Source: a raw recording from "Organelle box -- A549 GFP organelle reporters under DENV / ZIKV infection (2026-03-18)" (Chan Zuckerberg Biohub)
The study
Live A549 human lung adenocarcinoma cells, each well carrying one GFP-tagged organelle marker (MAP4, TOMM70, VPS35, ATG101, ATP1B3 or RAB11A), were imaged in 3D every 6 h on a spinning-disk confocal in two uninfected wells, one Dengue-infected and one Zika-infected well per marker.

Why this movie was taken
It is one uninfected control field (well B6) of the RAB11A set, which has 18 control, 9 Dengue and 9 Zika fields, for comparison with the infected wells. Left: GFP-tagged RAB11A, a marker for recycling endosomes, as a maximum projection that may not span the cells' whole depth, reduced in size, gamma 0.7, fixed contrast; the brightest parts can saturate. Right: label-free phase reconstructed from brightfield, one plane, same field. Virtual-stain channels are not shown. 0.353 µm per pixel. Only 4 frames, at 0, 6, 12 and 18 h after the first frame; cells can move, divide or detach unseen between them. Bleaching, drift and focus are uncorrected. Nobody chose the field for its content; fields of one well may overlap and are not independent replicates.

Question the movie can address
Without virus, what do the RAB11A signal and the cells' shape, number and arrangement look like over 18 h, and does anything change?

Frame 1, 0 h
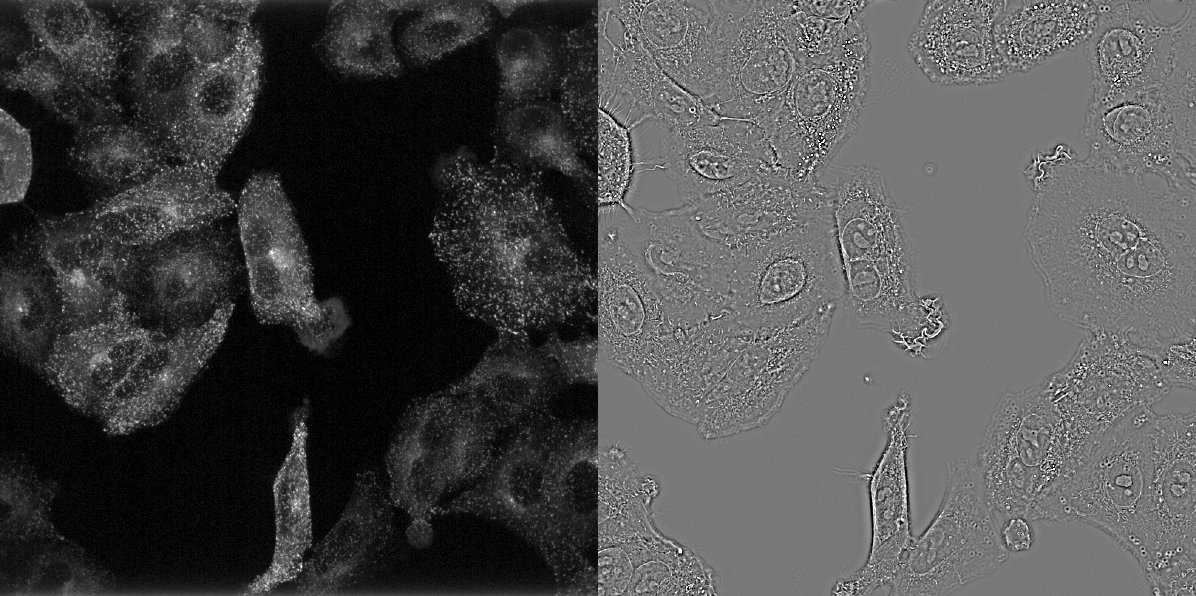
These uninfected A549 cells are spread in epithelial islands with open substrate over about a quarter of the field, and they show the recycling system at rest, the baseline for the Dengue and Zika wells. From other work, RAB11A on recycling endosomes works with effectors and the motor myosin Vb to carry endocytosed membrane and receptors back to the surface (PMC6328864), and RAB11 endosomes gather at the mother centriole of the interphase centrosome (PMC8933627).

Both parts of that layout are visible now. GFP-RAB11A marks fine puncta throughout the cytoplasm, and several cells also have a brighter cluster beside the nucleus, clearest in the elongated cell at the gap, where it lies next to two nuclei and probably marks the centrosomal hub. The broad, thin cell across the gap also concentrates the marker near its two nuclei, but carries many more puncta out to its margin. Nuclei are dimmer than the cytoplasm, and the level varies from cell to cell, probably through expression and cell thickness.

The elongated cell extends a ruffled protrusion with hazy signal and few puncta, suggesting mostly cytosolic RAB11A there; the broad cell has a smaller hazy ruffle. Both cells look binucleate, perhaps from incomplete cytokinesis. In the neighbouring island, though, a straight boundary runs between two close nuclei, each with its own cluster on the outer side, so these are probably two cells. One compact cell with retraction fibres may be entering mitosis or detaching; a single time point cannot decide.

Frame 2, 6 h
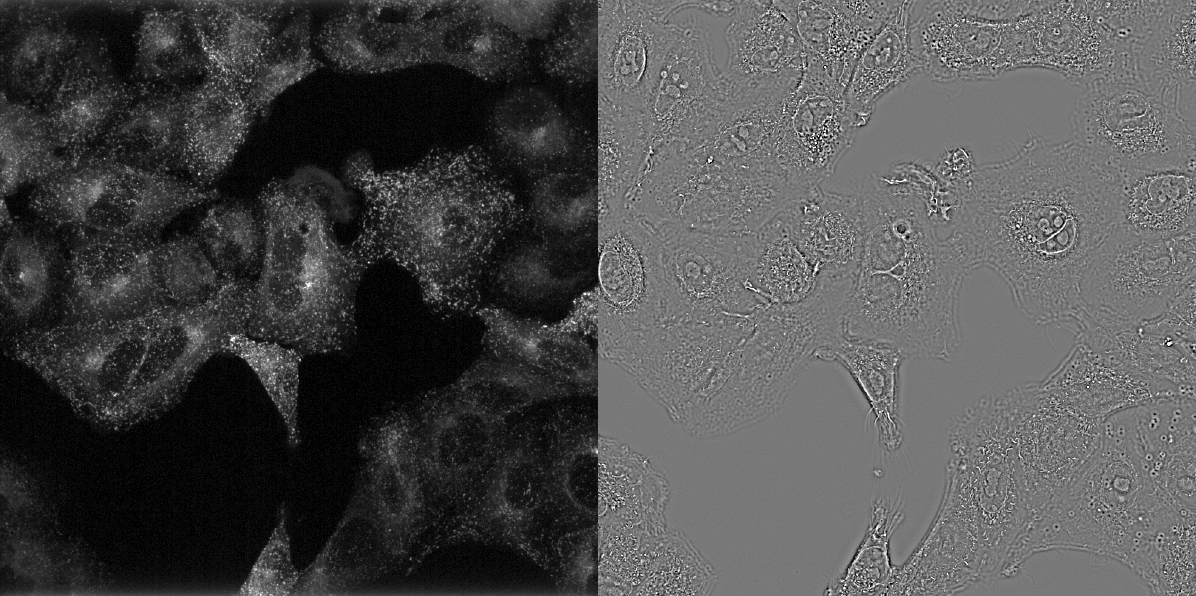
The uninfected cells remain motile and are closing the gap while keeping their recycling layout; bare substrate falls from about 27% to 18% of the field. The broad cell has migrated bodily, its nuclei moving about 27 µm, and now touches the binucleate cell, which has flattened and widened. The binucleate cell's ruffle is now at the opposite end, so its front has repolarised, yet the RAB11A hub stays beside both nuclei. The new ruffle is again hazy and poor in puncta, supporting mostly cytosolic marker there, and the broad cell still has a small ruffle next to it. A round, GFP-excluding vacuole 3 to 4 µm across lies against the upper nucleus, well behind the ruffle; it might be a macropinosome that has moved inward.

Where one slender, bright cell lay, two similarly bright cells now taper toward each other, with retraction fibres reaching into the gap and a small body midway between them. They are probably daughters that moved apart after an unseen division, and the body could be a midbody remnant or debris; migration from outside is possible. Two compact cells beside the binucleate cell, where one larger dim cell lay, may be another such pair. The compact cell with retraction fibres is no longer recognisable; respreading, division and detachment all remain possible.

In the island beside them, a thin RAB11A-bearing line marks the boundary between the two close nuclei, with a cluster on each outer side, so these still look like two adjoining cells.

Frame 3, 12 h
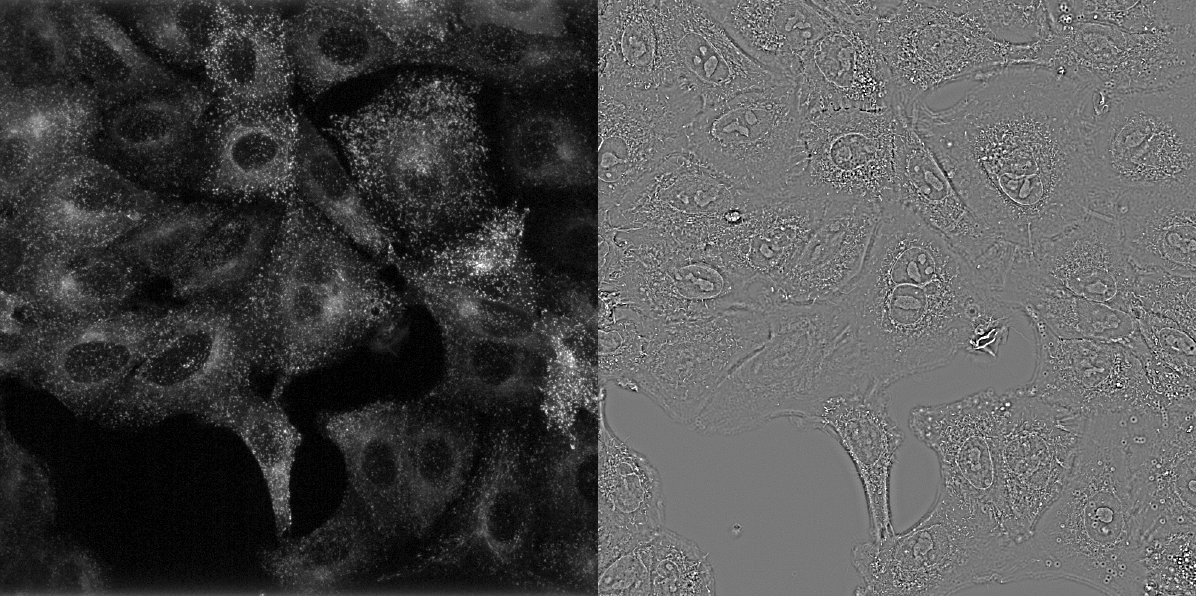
The uninfected sheet keeps closing by migration and spreading, leaving about 9% of the field bare, with its recycling layout intact. The broad cell's nuclei have moved another 24 µm, taking it into the upper gap, now largely filled, with a slender cell between it and its neighbours. The binucleate cell has spread toward the remaining central opening, and its ruffle now faces that space. All three ruffles so far faced open substrate, which fits local Rac-driven actin assembly with protrusion inhibited at contacts. At 6 h, however, the cell also bordered free space where it did not ruffle, so openness alone does not choose its front. Its RAB11A hub stays beside the paired nuclei, and the ruffle is again hazy, with a small vacuole beside it, which fits macropinocytosis without proving it.

Two possible divisions look firmer or weaker now. The two compact, dim cells beside the binucleate cell have flattened side by side, as respreading daughters would. The upper tapered cell now reaches a dim cell below; its bright partner is not recognisable, leaving that pair unconfirmed. In the lower island, the two once-close nuclei have moved about 30 µm apart with a visible boundary between them, so these are separate cells, each keeping its own RAB11A cluster.

Two strongly labelled cells now stand out on the right, one with a dense cluster. They probably moved in from the edge, where an equally bright cell lay before, so they need not mean rising RAB11A.

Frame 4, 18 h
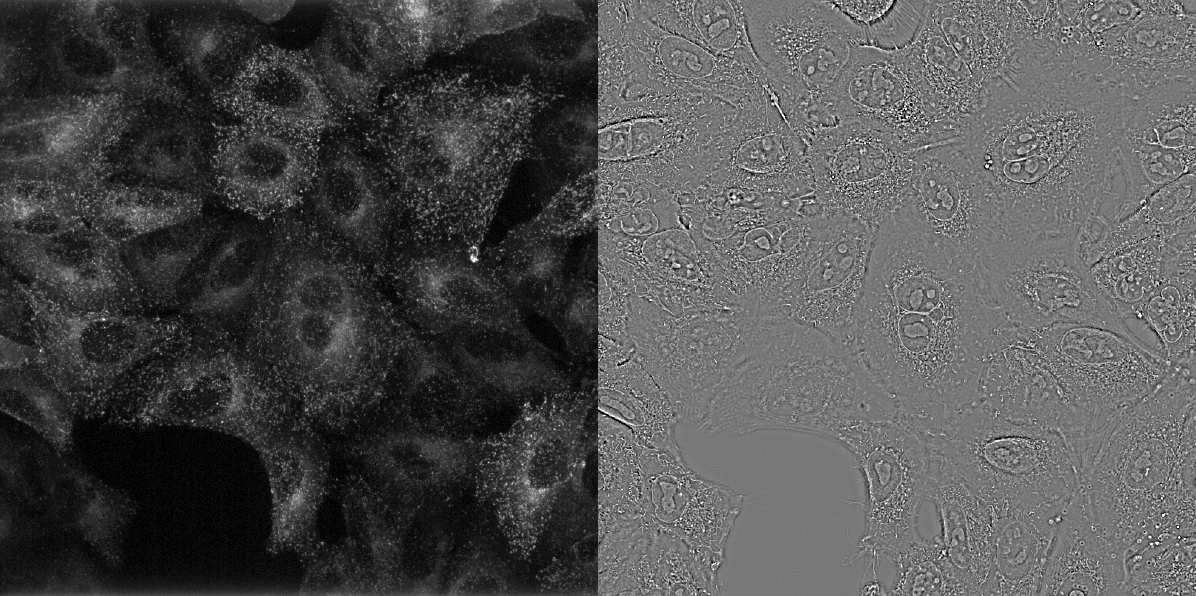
The uninfected sheet has nearly closed its central opening, and the binucleate cell has settled into that space. One larger opening of about 2,300 µm² remains beside the tapered cell, roughly 5% of the field. With neighbours all around, the binucleate cell shows no obvious ruffle, which is consistent with contact inhibition of protrusion, though one cell at one time point cannot show the cause. Its RAB11A still concentrates beside the paired nuclei, but in a band about 90 µm² in area, up from about 50, and dimmer at its peak, probably because the cell is flatter. A fine GFP line near this hub may be a tubular recycling endosome. The slender cell bordering the remaining opening has widened as neighbours advanced into that space.

Of the two strongly labelled cells, one is probably the cell now spread at lower right, with separate puncta around a clear nucleus. Its lower brightness fits thinning, without requiring loss of RAB11A. The other may be the tapering cell now at the right edge. The broad cell narrows to a bright ring, which lies where the dense-cluster cell was; it could be membrane left by either cell, or debris. A rounded cell with retraction fibres at the top edge may be dividing or detaching.

Over 18 h the nuclei in the field rise from roughly 30 to roughly 45. This control therefore shows crowding and spreading, while puncta stay equally dense in the cells and no field-wide shift in RAB11A layout is established.

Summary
RAB11A is known to help return endocytosed membrane and receptors to the surface, often through a hub near the centrosome. These uninfected A549 cells keep that layout while they spread and crowd together. At 0 h, epithelial islands border a wide gap; GFP-RAB11A marks cytoplasmic puncta, with brighter juxtanuclear clusters in some cells. By 6 h the broad cell has migrated about 27 µm to meet the binucleate cell, whose ruffle has switched ends while its hub stays beside its nuclei. By 12 h the upper gap is largely filled, and the ruffle faces the remaining central opening. By 18 h that opening has nearly closed, the binucleate cell is surrounded and shows no obvious ruffle, and its hub is broader and softer. Bare substrate falls from about 27% to 18%, 9% and 5% of the field, mostly one opening beside the tapered cell at the end. Migration and spreading visibly contribute. Division probably adds cells, but no mitosis was caught; the best candidate is a dim cell replaced by two compact cells at 6 h, which flatten side by side by 12 h. Two close nuclei in the lower island prove to belong to separate cells that move apart. Rounded cells with retraction fibres at 0 and 18 h could be dividing or detaching.

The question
The movie answers this partly. In all four frames, RAB11A appears as puncta at a steady density of about 11 per 100 µm² of cell, with juxtanuclear clusters in some cells and strong differences between cells; no field-wide redistribution is established. Clusters may be slightly softer at 18 h, but their count depends on how they are defined, and thickness, overlap, bleaching and focus also affect signal. Cell arrangement clearly changes: separated islands become a nearly continuous sheet, and elongated cells widen or gain neighbours. Nuclei rise from roughly 30 to roughly 45, but six-hour gaps leave division and immigration unresolved, and losses could be missed. Three other uninfected fields also fill in over 18 h, so crowding is a usual part of this control. It warns that crowding alone changes cell shape and may change how compact RAB11A looks. This field cannot define any viral effect.

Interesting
1. The binucleate cell's ruffle faces different free spaces at 0, 6 and 12 h, then is absent among neighbours at 18 h. Open substrate may permit its front, but at 6 h the cell also bordered free space without ruffling there, so something else chooses the side. Confidence is low to moderate, from one cell; imaging every few minutes with a Rac biosensor, then reopening space beside it, would test this.

2. Its ruffles carry hazy GFP with few puncta. A GFP-excluding vacuole lies against a nucleus at 6 h and another beside the ruffle at 12 h. Mostly cytosolic RAB11A and macropinocytosis could explain this. Confidence is moderate for the first and low for the second; a free-GFP control, fluorescent dextran uptake and macropinocytosis inhibitors would help.

3. Two cells that both look binucleate share a juxtanuclear RAB11A concentration, but the broad one also carries dense puncta to its margin. Its concentration stays about 2.5 to 3 times the surrounding level as it migrates, while the other cell's hub is more compact at first and broadens by 18 h. The difference is one of degree; spreading, motor balance or expression could cause it. Centrosome and microtubule labelling with endogenous RAB11A staining would test it.

